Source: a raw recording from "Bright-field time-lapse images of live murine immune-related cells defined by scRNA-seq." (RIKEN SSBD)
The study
The depositors filmed single live mouse cells in bright field, then isolated each with an automated cell picker and assigned its type by single-cell RNA sequencing. One set covers three cell lines (T cell, leukemia, hematopoietic progenitor); the other covers primary blood CD4+ T, CD8+ T and B cells.

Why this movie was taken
It is one of many recordings in a collection pairing live-cell images with sequencing-defined cell types, and was not chosen for a particular event. It shows one cell typed as the leukemia line; the three lines were apparently imaged as a mixture (inferred from the file name). No treatment, stimulus or control is recorded; medium, temperature and substrate are unknown. Nikon Ti2-E inverted microscope, 20x objective, transmitted light, one focal plane, no fluorescent marker: brightness is optical contrast and depends on focus. 30 frames, 1 min apart, 0 to 29 min. The field is a 32 x 32 µm crop, enlarged 4x (bicubic) to 0.08 µm per pixel, with fixed contrast. The crop appears re-centred on the cell in each frame (inferred), so travel across the dish cannot be read. No structures are labelled.

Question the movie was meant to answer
No specific question is stated for this movie; what do the cell's shape, outline and internal texture look like over 29 min, and do they change?

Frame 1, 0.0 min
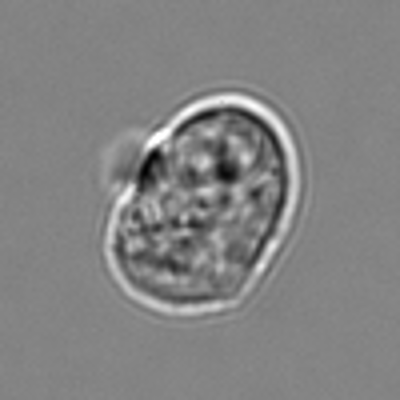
This is a single mouse leukemia-line cell, a blood-lineage cell that grows without the restraints of normal differentiation. Cells of this kind usually carry a large nucleus relative to their cytoplasm. Beneath the membrane, an actomyosin cortex holds tension against internal pressure: even tension rounds the cell, while local weakening or actin assembly lets blebs or protrusions form. With no stimulus recorded, the movie probes only the cell's spontaneous behaviour, asking whether its cortex and interior rearrange over half an hour.

The cell now appears intact but not at rest in a round shape. Its sharp edge, interrupted only at one notch, and its contrasting interior argue against a lysed, emptied cell. It is about 18 µm long and 13–14 µm wide, with one flattened flank ending in a blunt corner, so cortical tension or attachment is probably uneven. At the notch, on the opposite flank, a faint lobe reaching about 3 µm lies outside the edge beside a dark patch; it could be a bleb or protrusion out of the focal plane, or an adhering vesicle or fragment. The broader, rounded end may hold the nucleus, its dark spot perhaps a nucleolus, whereas the finely granular other half is probably organelle-rich cytoplasm. Without labels, both identities are guesses.

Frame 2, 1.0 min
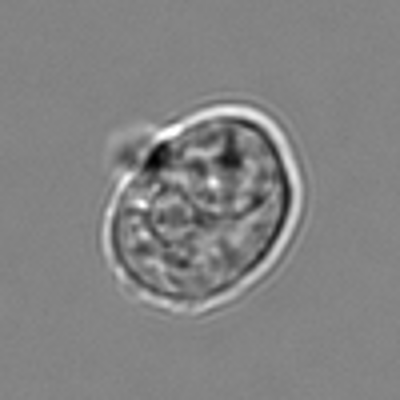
The cell is evening out its cortex: within a minute the flattened flank has bowed outward and its blunt corner has been absorbed, leaving a more compact oval about 1 µm shorter. Recoil this fast fits actomyosin tension redistributing along the membrane, or a weak attachment at the corner letting go, and needs no growth or volume change. The notch has not relaxed. Its dark patch and the faint lobe outside persist, the lobe now with a darker core, which makes a passing bleb less likely but does not separate a stable protrusion from an adhering particle.

The interior has also rearranged or tilted through the focal plane. A curved boundary now sets off the rounded end, with the dark spot still inside, modestly supporting my guess that the nucleus lies there. Beside it, a ring about 3.5 µm across could be a vacuole or a nuclear lobe. A slight focus change could have revealed both, so neither need be newly formed.

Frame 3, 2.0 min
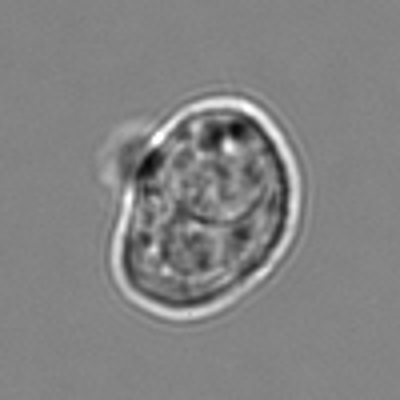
The cell is deforming again, so the rounding at 1 minute was a temporary relaxation, not a return to rest. The flank below the notch has drawn in by about 1 µm and is now slightly concave, narrowing the cell while both ends stay rounded. A local rise in cortical actomyosin contraction, with cytoplasm pushed toward the ends, would do this within a minute, although rolling could contribute. The lobe at the notch now looks somewhat broader, about 4 µm, with a rounded outer edge. That favours a bleb or protrusion over an inert particle, but defocus could also enlarge it.

Inside, the boundary has resolved into a smooth, thin arc around a finely mottled compartment about 8 µm across, strengthening the case for a nucleus. My nucleolus guess now looks weak: paired dark spots lie near the cortex at that end, more like granules or vesicles. The earlier ring is no longer distinct, but a rounded region now sits across the arc, perhaps a second nuclear lobe or a vacuole.

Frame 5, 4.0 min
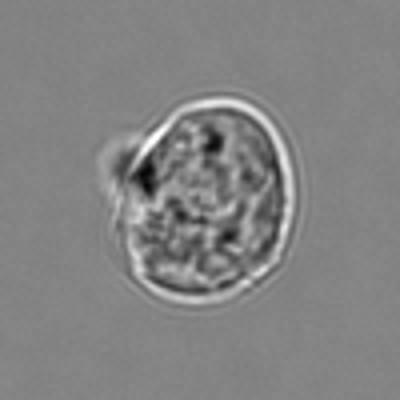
The cortex tightens and then lets go. By 3 minutes the concavity has deepened into a waist just below the notch, with the opposite lower flank flattened; by 4 minutes the waist has filled out and the flank above the notch has become straight, as if pulled taut. A contraction that rises and shifts along the cortex within a minute or two would explain this, though rolling remains possible. The lobe persists throughout, and at 4 minutes a faint second edge runs from it down the relaxed flank. This could be a thin membrane fold or sheet, or a shallow bleb, and further weakens the inert-particle idea.

The outline is now about 1 µm shorter and its rim thinner, so a changed height in focus, rather than volume loss, may account for it. The same shift may explain why the nuclear arc, clear at 3 minutes, is now broken; it is not evidence of envelope breakdown. The rounded region I suggested as a second nuclear lobe cannot be followed, so that idea weakens.

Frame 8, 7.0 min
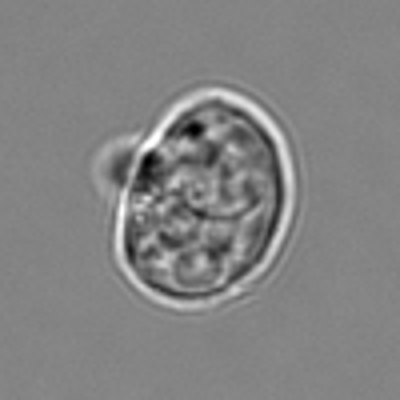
The cell goes through another round of uneven tension and recovery, and its margin comes apart briefly on the lower flank. By 5 minutes the cell has pinched in beside the lobe; its lower flank is flattened from a blunt corner to a gap of about 3–4 µm in the outline, where a thin strand reaches outside the cell. By 6 minutes this gap has closed, while the edge below the lobe has become thin and indistinct. At 7 minutes the rim is smooth again except for a small break near the earlier gap, and the cell is about 1 µm longer, so the earlier shortening was reversible. Cycling actomyosin contraction probably drives the shape changes; the gap and strand could be a first, small protrusion or a thin adhesion to the dish. The lobe and notch keep their place while other flanks change, making rolling a weaker explanation.

The lobe's persistence also argues against an ordinary bleb, which in other cells usually retracts within a minute or two (PMC4632591); a stable protrusion or attached vesicle fits better.

The presumed nuclear arc is clear again, supporting focus or tilt rather than envelope breakdown. A rounded body appears beside the gap at 5 minutes, about 5 µm across, with a smaller ring there afterward: possibly a vacuole, or a bleb overlapping the cell.

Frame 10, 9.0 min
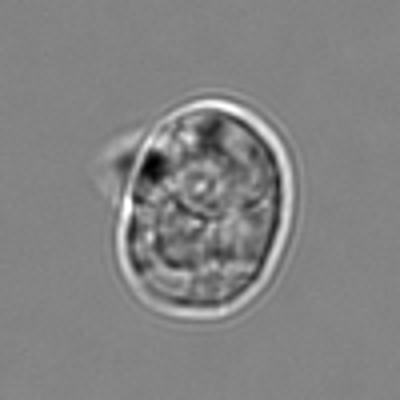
The cell pushes out a short-lived, pointed protrusion and takes it back within two minutes. At 8 minutes the lower flank extends about 3 µm into a sharp tip with fine spikes, its sides drawn in concavely; by 9 minutes a smooth oval has returned, nearly the same size as before. Blebs are pressure-driven and usually round, so this angular form better fits an actin-built ruffle with filopodia, or membrane held taut by a brief adhesion and then released. It rises where the margin was open at 5 minutes and slightly broken at 7, so this stretch of cortex was probably active or attached beforehand. It also lies about 140° around the cell from the lobe. In migrating T cells an actin-rich front lies opposite a rear uropod (PMC2808253), so the pair could mark a weak front–rear axis, though this is a guess.

The persistent lobe has changed from rounded to pointed, which favours a flexible membrane protrusion over an attached vesicle.

Inside, the nuclear arc fades and returns in pieces. A ring about 3.5 µm wide within it now has a bright centre, where a small dark spot lay before: perhaps a nucleolus or nuclear fold seen at another focus. The lower ring is gone, so a stable vacuole is less likely.

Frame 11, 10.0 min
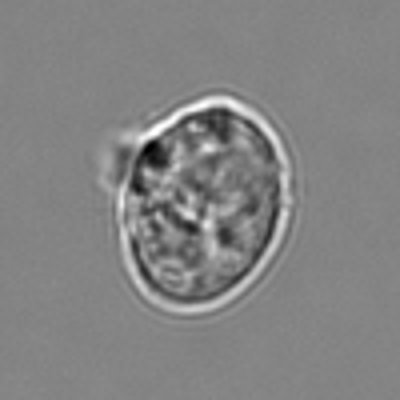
The cortex tightens again, this time along the flank above the lobe. Over one minute that flank goes from convex to nearly straight, even slightly concave, running taut between a blunt apex at the rounded end and a corner at the lobe's base. Length and width stay about the same, so the cell is changing shape without clear swelling or shrinkage. The same flank straightened at 4 minutes, so contraction may recur here, or the lobe may anchor the membrane so that tension pulls the edge straight.

The lobe has shortened slightly and gone from pointed to blunt, further support for a flexible protrusion. The dark patch stays beside its base at the new corner, so the two are probably linked, perhaps as one out-of-focus structure.

The bright-centred ring has vanished and the nuclear arc is reduced to dark fragments. My nucleolus reading of the ring now looks weaker: a small granule out of focus could produce such a ring.

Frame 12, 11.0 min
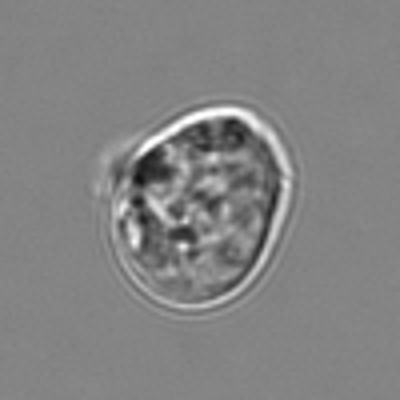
The cell's tension shifts again: the taut flank above the lobe relaxes to a gentle curve while the opposite lower flank draws straight, ending at a new blunt corner. The cell shortens by about 0.7–1 µm and stays about as wide, so cytoplasm may have moved partly into its height, which this single plane cannot measure.

Below the lobe, the margin bows outward slightly behind a thin rim, with elongated bright patches and a row of dark spots just inside. This could be a shallow bleb, where membrane lifts from weakened cortex, or a fold seen at a different focus. The lobe changes form, its dark core smaller than a minute ago, but it still reaches about 2.6 µm beyond the edge, almost as far as before. The flank can therefore slacken without the lobe being lost, which argues for a change in the cortex itself rather than release of a pull at the lobe's base.

The dark patch beside it has spread inward, and the interior is coarser, with no traceable nuclear arc. Organelle movement, tilt or focus could explain this, so the nucleus cannot be placed here.

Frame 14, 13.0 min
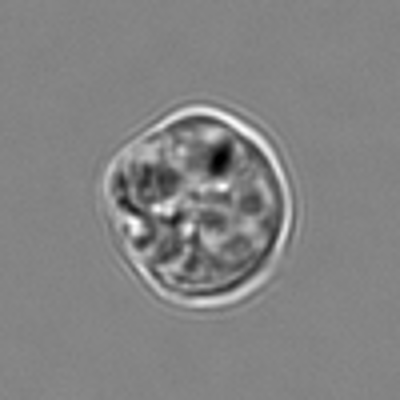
The cell loses its long-standing lobe and becomes rounder in the same step. The lobe, prominent a minute earlier, is only a faint trace against the edge by 12 minutes, and by 13 minutes a smooth, blunt corner stands in its place with no separate projection. As the lobe goes, the margin at its base moves outward by up to 1 µm and the cell shortens and widens, to about 16 by 15 µm by 13 minutes. The body may have bulged into the lobe's base as cytoplasm flowed in; the lobe could instead have folded over or under the cell, out of view. A rim that is less sharp now leaves room for a change of height or focus. Straight flanks on both sides of the corner suggest that cortical tension remains uneven.

The dark patch that sat against the margin here now lies about 3 µm inside it, as bulging would predict. Just inside the corner, a curved dark band beside bright spots may be the old notch, now an infolded membrane, or displaced granules. A compact dark body about 2 µm long lies below the apex, where a dark crescent hugged the cortex at 12 minutes. It could be one granule moving inward, but that link is uncertain. The coarse, blotchy interior still shows no identifiable nucleus.

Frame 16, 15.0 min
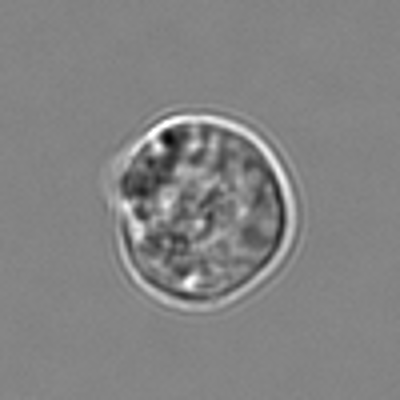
The cell pulls its margin back from the lobe site and rounds up, leaving a small projection there. By 14 minutes a faint point extends nearly 2 µm where the smooth corner had been; by 15 minutes it is lower and blunter. It is much smaller and fainter than the lobe seen through 11 minutes, so it may be a remnant uncovered as the body withdraws, or a new protrusion at the same site. The opposite upper flank, straight at 14 minutes, is curved by 15, so cortical tension is probably more even. The outline is about 0.5–1 µm smaller each way than at 13 minutes, perhaps because the cell is taller.

The dark patch is back against the margin at the projection's base, and the curved band has faded, which fits a fold opening or leaving focus. The compact dark body, if it is the same one, has shifted about 4 µm toward this side in two minutes; transport, cytoplasmic flow or rolling could carry it. No nuclear boundary is identifiable in the finer-textured interior.

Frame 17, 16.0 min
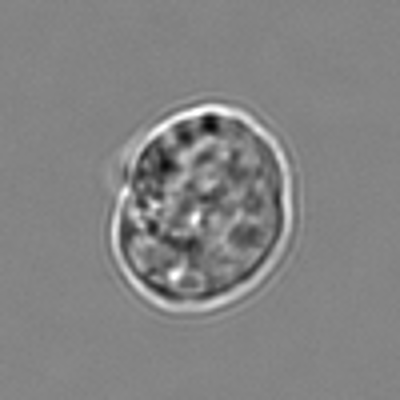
The cell loses its brief roundness: within a minute it lengthens by about 1 µm into a narrower-topped oval. The margin just below the lobe site bows out, while the body edge beside the projection's base draws in, leaving a small step. Uneven cortical contraction, pushing cytoplasm toward both ends, would explain this. The projection stays outside, a little clearer now that the body rim has drawn back behind it, but is still much fainter than the original lobe.

The step, the bright granule near the lower cortex and a diffuse dark region near the opposite flank all shift in the same sense by roughly 10°, so the whole cell may have turned slightly, rather than each structure being transported separately. A ring about 2 µm across, like a small vesicle or vacuole, has appeared beside the bright granule.

Two compact dark bodies now sit beneath the upper cortex, one at the apex and one nearer the lobe. They could be granules or vesicles. The one nearer the lobe lies about where the same turn would carry the body seen a minute earlier. The nucleus still cannot be placed.

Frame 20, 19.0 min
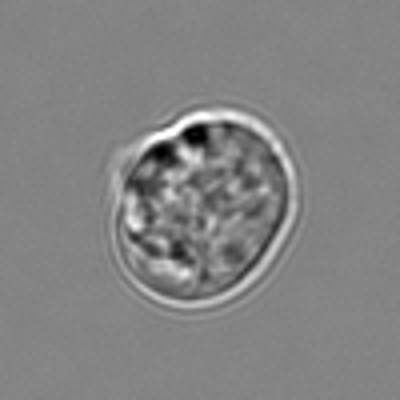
The cell runs through another cycle of uneven cortical tension, ending with one flank buckled inward and another bulging out. By 17 minutes both long sides are drawn nearly straight and the apex is narrow. By 18 minutes the flank opposite the lobe site has rounded again, while the margin below it has flattened. At 19 minutes that margin bows out behind a thin rim over a smoother crescent, with dark spots lined up inside, much as at 11 minutes. At 17 minutes, however, behind a margin that had not bowed out, a dark curved line about 6 µm long already set off a bright crescent holding a 2–2.5 µm ring. An internal fold or vacuole therefore explains the crescent at least as well as a shallow bleb, and the bulge may lie over it.

Above the lobe site, the flank goes from straight to notched in the last minute, probably through local contraction. The two dark bodies lie on either side of the notch, apparently after about 2 µm of movement toward the lobe. The diffuse dark region moves the opposite way around the cell, so deformation or rolling is likelier here than simple turning. The projection at the lobe site stays faint, and overall size changes little.

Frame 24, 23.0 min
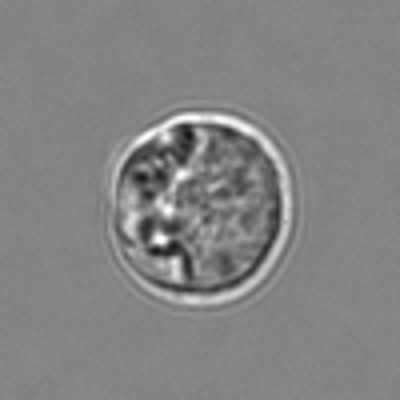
The cell releases a sharp local pinch and rounds up, probably as cortical tension becomes more even. The notch above the lobe site deepens at 20 minutes while the cell lengthens by about 1 µm, and the lobe briefly returns as a faint sheet along that flank, reaching about 2 µm outside it. By 21 minutes the notch has mostly opened, the sheet has shrunk again and a shallow dent marks the opposite flank. The cell is a broad oval at 22 minutes and nearly circular by 23, about 15 µm across, with only a faint edge left at the lobe site. Pinch and sheet come and go together, so the same local contraction may squeeze membrane outward there, or simply lift it into view.

The interior is now clearly sided. Coarse granules fill the lobe side, beside a large, finely mottled region that is plausibly the nucleus; its diffuse dark spot has held position since 19 minutes, so a nucleolus is possible. Where two compact dark bodies lay there are now clusters of smaller granules, which may be the same material better resolved or dispersed. From 21 minutes a dark, hooked boundary sharply encloses the clear wedge at the lower margin, and it outlasts the bulge, further favouring a fold or vacuole over a shallow bleb.

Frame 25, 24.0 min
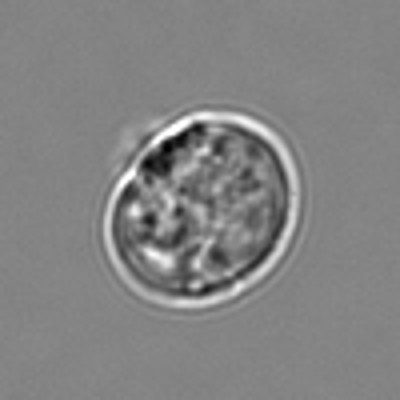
The cell loses its roundness within a minute as its cortex tightens unevenly, so the even tension at 23 minutes was another brief pause. The flank beside the lobe site flattens and ends in a small step, the opposite side straightens, and the cell lengthens parallel to them by about 1 µm into an oval of about 16 by 13–14 µm. Contraction across the short axis, pushing cytoplasm toward both ends, would do this. A faint lobe again reaches 2–2.5 µm outside the flattened flank, about 2 µm nearer the apex than at 20 minutes. It may be the same membrane unfolded and shifted, or a new protrusion nearby. As at 20 minutes, it shows when the flank beside it is drawn in, which ties it to local contraction.

Dark granules now form a compact band about 5–6 µm long under that flank, perhaps carried there by cytoplasmic flow or compressed by the flattening cortex, though tilt could also align them. The hooked boundary around the clear wedge is blurred into segments, but the bright wedge and a dark upright border can still be traced, so a fold or vacuole both remain possible. The mottled region persists, but its diffuse dark spot is less distinct among several small ones, weakening the nucleolus guess.

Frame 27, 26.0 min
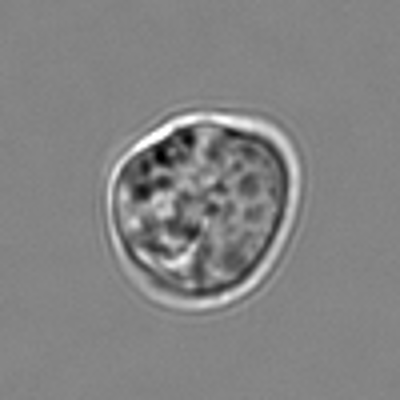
The cell lets its margin bulge below the lobe site, then restores a firm edge as tension redistributes. At 25 minutes that margin is thin and faint over a zone nearly free of dark granules, while the apex is pinched to a point between straight flanks. By 26 minutes the rim is continuous again and dark granules have spread into the zone. A shallow bleb, filled first by fluid cytoplasm and then backed by rebuilt cortex, would fit this order, though a focus change could also thin the rim. The cell is rounder, about 16 by 14–15 µm, but the flank beside the lobe site remains flattened and the lobe is almost out of view.

The mottled region now looks smoother, with several round, soft-edged dark spots up to 2 µm wide. This could be a nucleus with multiple nucleoli or dense chromatin clumps, although vesicles could look similar. The bright wedge and its dark border are sharp again at the junction with the granular side, as expected of one lasting structure drifting in and out of focus.

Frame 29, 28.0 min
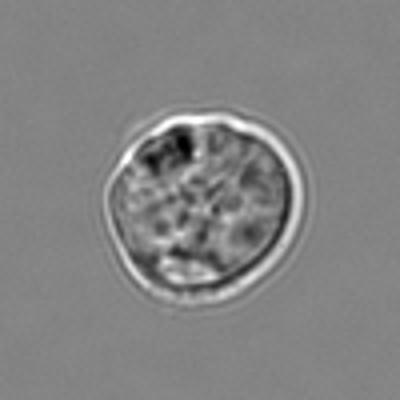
The cell shifts its cortical tension again and gathers its granular cytoplasm back into a tight patch. At 27 minutes a blunt corner with a thin, kinked rim forms below the flank beside the lobe site, while the opposite lower flank straightens. By 28 minutes both have softened into a rounder outline of about 16 by 15 µm, though the upper margin is faceted. Size barely changes, fitting redistributed contraction.

The dark granules, spread over 6 µm or more at 26 minutes, now form a cluster about 4 µm wide beneath that flank, as compact as the band at 24 minutes, so this is a regathering rather than a first accumulation. From 26 to 28 minutes they shift about 1 µm toward the apex, while the clear wedge and nearby soft dark spot move the opposite way around the cell, so cytoplasmic flow or deformation is likelier than simple in-plane turning.

The wedge shows parallel streaks at 27 minutes, then becomes a lens about 5 µm long with a dark inner border: stacked membrane folds or a flattened vacuole both fit. Mottling now extends across the centre, so the presumed nucleus has no clear limit.

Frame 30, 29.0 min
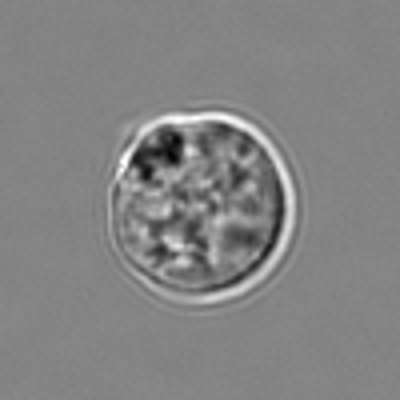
The cell rounds up again as its cortical tension becomes more even, narrowing by about 1 µm to roughly 15 µm in every direction, as round as it has been. The lower flanks now curve smoothly, but a shallow dent remains at the apex and a small step interrupts the flank beside the lobe site, where a thick rim meets a thinner one and a faint trace still lies outside. The cortex has therefore not fully relaxed. A taller cell could account for the narrowing without volume loss.

The dark granules stay clustered under that flank and shift less than 1 µm away from the apex, so their gathering at 28 minutes has held, perhaps through crowding or tethering. The lens breaks into bright patches 1–2 µm farther inside, with grey cytoplasm between them and the margin. That weakens the flattened-vacuole reading and favours folds, although focus or tilt could also contribute. The soft dark spot persists but is broader, and the nucleus still has no clear limit.

Across 29 minutes, the cell repeatedly deforms and recovers without visible division or lysis, consistent with an active cortex.

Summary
This leukemia-line cell probably shapes itself through a contractile actomyosin cortex working against internal pressure. Uneven tension flattens or pinches the margin, and recovery rounds it. The movie shows the shapes, not the motors, so this mechanism is inferred.

The cell starts as an angular oval, about 18 by 13–14 µm, with a faint lobe at a notch. It pinches at 2–3 and 5 minutes and recovers by 7. Its lower margin opens briefly at 5 minutes, and a spiky 3 µm protrusion rises there at 8 and is gone by 9. The lobe stands out through 11 minutes, then drops sharply out of view by 12–13 as the cell becomes rounder. Afterward it is only a small trace, except for partial returns at 20 and 24 minutes, each with a drawn-in flank. The cell is nearly circular at 23, elongates again at 24 and ends about 15 µm across, still dented.

Inside, a dark patch lies under the lobe from the start. Dark granules occupy that side and form a compact cluster at 24, spread at 26 and regather by 28. The finely mottled region opposite may be the nucleus. No division or lysis is visible.

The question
The movie answers the question partly. Outline changes are clear: the cell is angular at 0 minutes, oval at 7, cornered at 13, nearly circular at 23 and slightly dented at 29. Its length-to-width ratio is about 1.2–1.4 through 11 minutes and mostly 1.0–1.2 afterward, so there is a rounding step around 12 with later fluctuation on top. The body's projected area ends about 8% below its start, no more than the swing seen within one minute at 3–4, so it is weak evidence of shrinkage; volume is unknown because height is not measured.

Texture also changes, from a nuclear-looking arc at 7 minutes to coarse patches at 13, a sided interior at 23 and a compact granule cluster at 28–29. Organelle identities, and true rearrangement versus rolling or focus, remain unresolved. One cell cannot define its type: of three other leukemia-line recordings, two show cells extending knobs and ruffles for most of the half hour, while one cell stays nearly round until its last minutes.

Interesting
1. The lobe keeps to one side of the cell, large at 0–11 minutes and small or intermittent later, and the spiky protrusion at 8 minutes rises about 140° away from it. It could be a uropod-like protrusion, an anchored membrane fold or an attached vesicle. One sister cell keeps a knob at one end with ruffles at the other, and some chronic lymphocytic leukemia cells polarize spontaneously with a rear uropod (PMC7010256), so a weak front–rear axis is plausible. I am confident of the sharp loss at 12, but not of the lobe's identity. Membrane and F-actin labels with z-stacks, plus ezrin or CD44 staining, would test this.

2. Dark granules stay mainly on the lobe side and gather there most compactly at 24–25 and 28–29. This could reflect polarity around the centrosome, which lies behind the nucleus in the uropod of migrating T cells (PMC2808253), or crowding by the nucleus. I am fairly confident of the clustering and unsure of the cause. Nuclear, lysosomal and centrosomal dyes, with nocodazole to remove microtubules, would separate these.

3. The cell changes shape within a minute, and a spiky protrusion appears fully only at 8 minutes, where the margin had opened at 5. This could mean alternating contractility and actin-driven probing. I am confident of the shape change and less so of the mechanism; one-minute sampling cannot establish a rhythm. Imaging every few seconds with LifeAct and a myosin reporter, with and without blebbistatin or Arp2/3 inhibition, across many cells, would test it.

